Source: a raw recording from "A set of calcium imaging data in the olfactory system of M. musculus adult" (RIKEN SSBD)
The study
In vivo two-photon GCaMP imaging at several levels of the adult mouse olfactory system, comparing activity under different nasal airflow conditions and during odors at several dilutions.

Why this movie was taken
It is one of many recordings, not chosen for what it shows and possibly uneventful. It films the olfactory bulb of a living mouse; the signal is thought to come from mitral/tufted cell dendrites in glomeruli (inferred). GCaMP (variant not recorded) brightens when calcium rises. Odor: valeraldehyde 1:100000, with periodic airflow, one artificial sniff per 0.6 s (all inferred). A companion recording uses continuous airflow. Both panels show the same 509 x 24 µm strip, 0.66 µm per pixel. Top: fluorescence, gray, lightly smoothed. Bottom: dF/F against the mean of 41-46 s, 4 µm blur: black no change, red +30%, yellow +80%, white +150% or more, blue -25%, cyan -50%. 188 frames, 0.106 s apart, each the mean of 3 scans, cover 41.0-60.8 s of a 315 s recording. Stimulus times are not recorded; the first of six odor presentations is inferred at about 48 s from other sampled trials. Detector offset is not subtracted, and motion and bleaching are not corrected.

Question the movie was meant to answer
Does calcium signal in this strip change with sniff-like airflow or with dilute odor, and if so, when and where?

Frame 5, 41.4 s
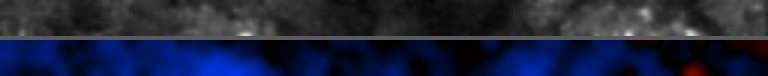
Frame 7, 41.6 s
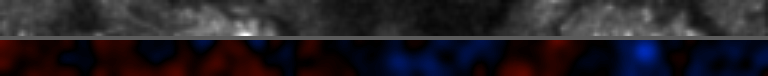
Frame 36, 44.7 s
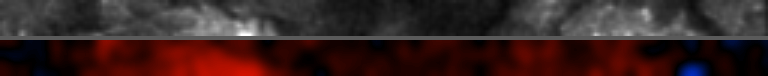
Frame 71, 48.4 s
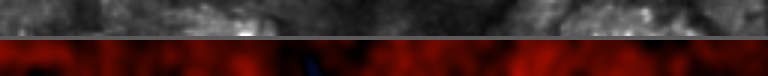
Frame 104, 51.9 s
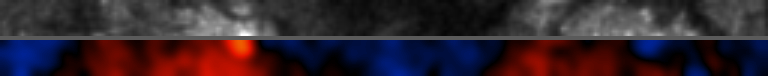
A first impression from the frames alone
Neuropil late in the airflow cycle is also the most odor-responsive. Seen: at 44.9 s both ends and the gap remain raised while much of the leading core has fallen, so these regions are late in the cycle. At 48.8 and 49.5 s the ends and gap respond strongly to odor, the second stretch moderately and the early core hardly at all. Sniff phase and odor sensitivity therefore appear linked, beyond the amplitude contrast in the notes. Inference: early tissue may have receptors sensitive to pressure, while late tissue may follow slower chemical or recurrent drive. Tufted cells fire earlier than mitral cells in other work, so a cell-type mix is another option. The late bead without an odor response is a useful exception.

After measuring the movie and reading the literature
Airflow timing and odor response: link unproven
In one mouse olfactory bulb strip, patches brighten up to about 60 ms apart with each puff of air, and one early patch barely responds to odor, but six patches and a single odor presentation are too few to show that late patches in general respond most.

The decisive test, airflow phase against odor response over many glomeruli, odors and animals, cannot be run here. There are about six bright patches in one strip, with one odor and one of six presentations.

What is seen is solid. Without odor, the strip pulses at 1.67 Hz under periodic airflow and not under continuous airflow. The left core leads the strip mean by 23-34 ms; both ends and the dark gap lag by 23-28 ms, and this map repeats after the odor (rho 0.93). Odor more than doubles brightness in the ends, gap and a lobe at 190-216 um while the core changes little; the odor map repeats under continuous airflow (0.92). Motion is about 0.03 pixel and scan timing accounts for at most a top-to-bottom lag of 15 ms.

Whether the two maps are linked is undecided. With lags measured before the odor, nine bright regions give rho 0.23-0.63 depending on the odor measure; without the core, seven regions give -0.11 to 0.21. That suggests one early, odor-insensitive patch makes the rule. Lags measured after the odor disagree: 0.62-0.87 with the core and 0.54-0.71 without. Counting one value per patch (n = 6), nothing reaches p below 0.066. The spatial-shift test is also weak: a planted link of rho 0.67 gives p = 0.11 (all). I trust the pre-odor lags more because odor may alter later phase, but I did not show that it does. A moderate link remains possible.

The first reader's exception is wrong: the late bead rises at least 126% to odor and saturates. The strongest odor responder is mid-phase, and within the second stretch the latest part responds no more than the earliest.

Background light may set some phases. The 190-216 um lobe oscillates with the same absolute amplitude as the gap, and a core-plus-gap mixture fits it. The fit is not proof, and both ends keep a late signal after the gap is subtracted.

Cause is untested. Pressure-sensitive receptors, recurrent drive and tufted-versus-mitral mixes cannot be separated here; measured odor latencies of the two cell types overlap. Sniff-locked glomerular activity with varied phases is already in print (PMC7378796), and the probable source, Iwata et al. 2017, could not be opened. This strip adds one case of known phase diversity and a hypothesis. The other five presentations and other strips of this dataset would be the next test.

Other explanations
1) Real but moderate lag-odor link: about 30%. For: all pre- and post-odor correlations with the core included are positive; post-odor results above. Against: n=6 patches, none with p below 0.066; pre-odor loss without the core. 
2) Shared neuropil or scattered light gives weakly airflow-driven, odor-active patches a late phase: about 15% as the main cause, more as a contributor. For: lobe amplitude 0.020 equals the gap's 0.018, core B 0.073; core plus gap traces leave no 1.67 Hz residual in the lobe (0.0002±0.0008). Against: any two phases can fit a third; both ends keep late remainders after gap subtraction (left end 0.012 at +17 ms, right end 0.022 at +20 ms). 
3) Airflow amplitude, not phase, tracks odor response (a description, overlapping the others): rho -0.74, p 0.04, n=8; continuous odor map -0.64, p 0.09; without core -0.66, p 0.16, n=6. 
4) Scan timing: row lag +9 to -6 ms top to bottom, in the direction of scan skew; too small and in the wrong axis for the left-right contrast. 
5) Motion: 0.03 px at 1.67 Hz; negligible for broad patches, not excluded for small bright spots including the bead. 
6) Tufted versus mitral cells: not testable without labels.

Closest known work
Nearest opened: PMC7378796: sniff-locked GCaMP in OSN glomeruli and in mitral/tufted cells, with preferred phases varying between glomeruli. Same: rhythm and phase diversity. Left as new: only the proposed phase-odor link, which is not established here. 
PMC13116878 (opened): airflow-driven amplitude varies by glomerulus, suggesting receptor dependence; no phase-odor comparison in the passages read. 
PMC6597857 (opened): clean-air responses in 22/231 superficial tufted and 0/89 mitral cells; odor latencies overlap strongly. 
PMC8059884 (opened): inhalation-linked glutamate timing varies with glomerulus and odorant. 
PMC12236928 (opened): earliest odor-activated glomeruli are consistent across concentrations; this is odor latency, not airflow phase. 
All were read as passages, not in full.

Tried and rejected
Correction to my first draft: the rho 0.63 (13 regions) and 0.70/0.82 (9 bright) from a check used lags averaged over pre- and post-odor; pre-odor lag alone gives 0.40 and 0.48/0.63. The draft also said the link disappears without the core; true only for pre-odor lag. 
Naive 32-bin rho 0.64 pre, 0.75 post rejected as evidence because neighbouring bins are not independent. Leave-one-ROI-out for 9 bright ROIs: pre 0.05-0.79, post 0.57-0.90. Gap-phasor subtraction is unstable where little remains. Half-rise times at 106 ms sampling do not order as the airflow lags: under continuous flow the core rises at 48.63 s, ends 48.66-48.67, gap 48.60. 
Could processing make it? The file is one plane, 20 of 315 s, three-scan averages, displayed with gamma and clipping. Averaging 106 ms blurs but does not create 60 ms left-right differences, fitted over about 12 cycles. Clipping lowers bright odor responses; unknown black offset distorts gap dF/F, not phase. Light mixing from an unresolved depth could shape both maps. The one-presentation excerpt could produce a chance link. No identical consecutive frames.

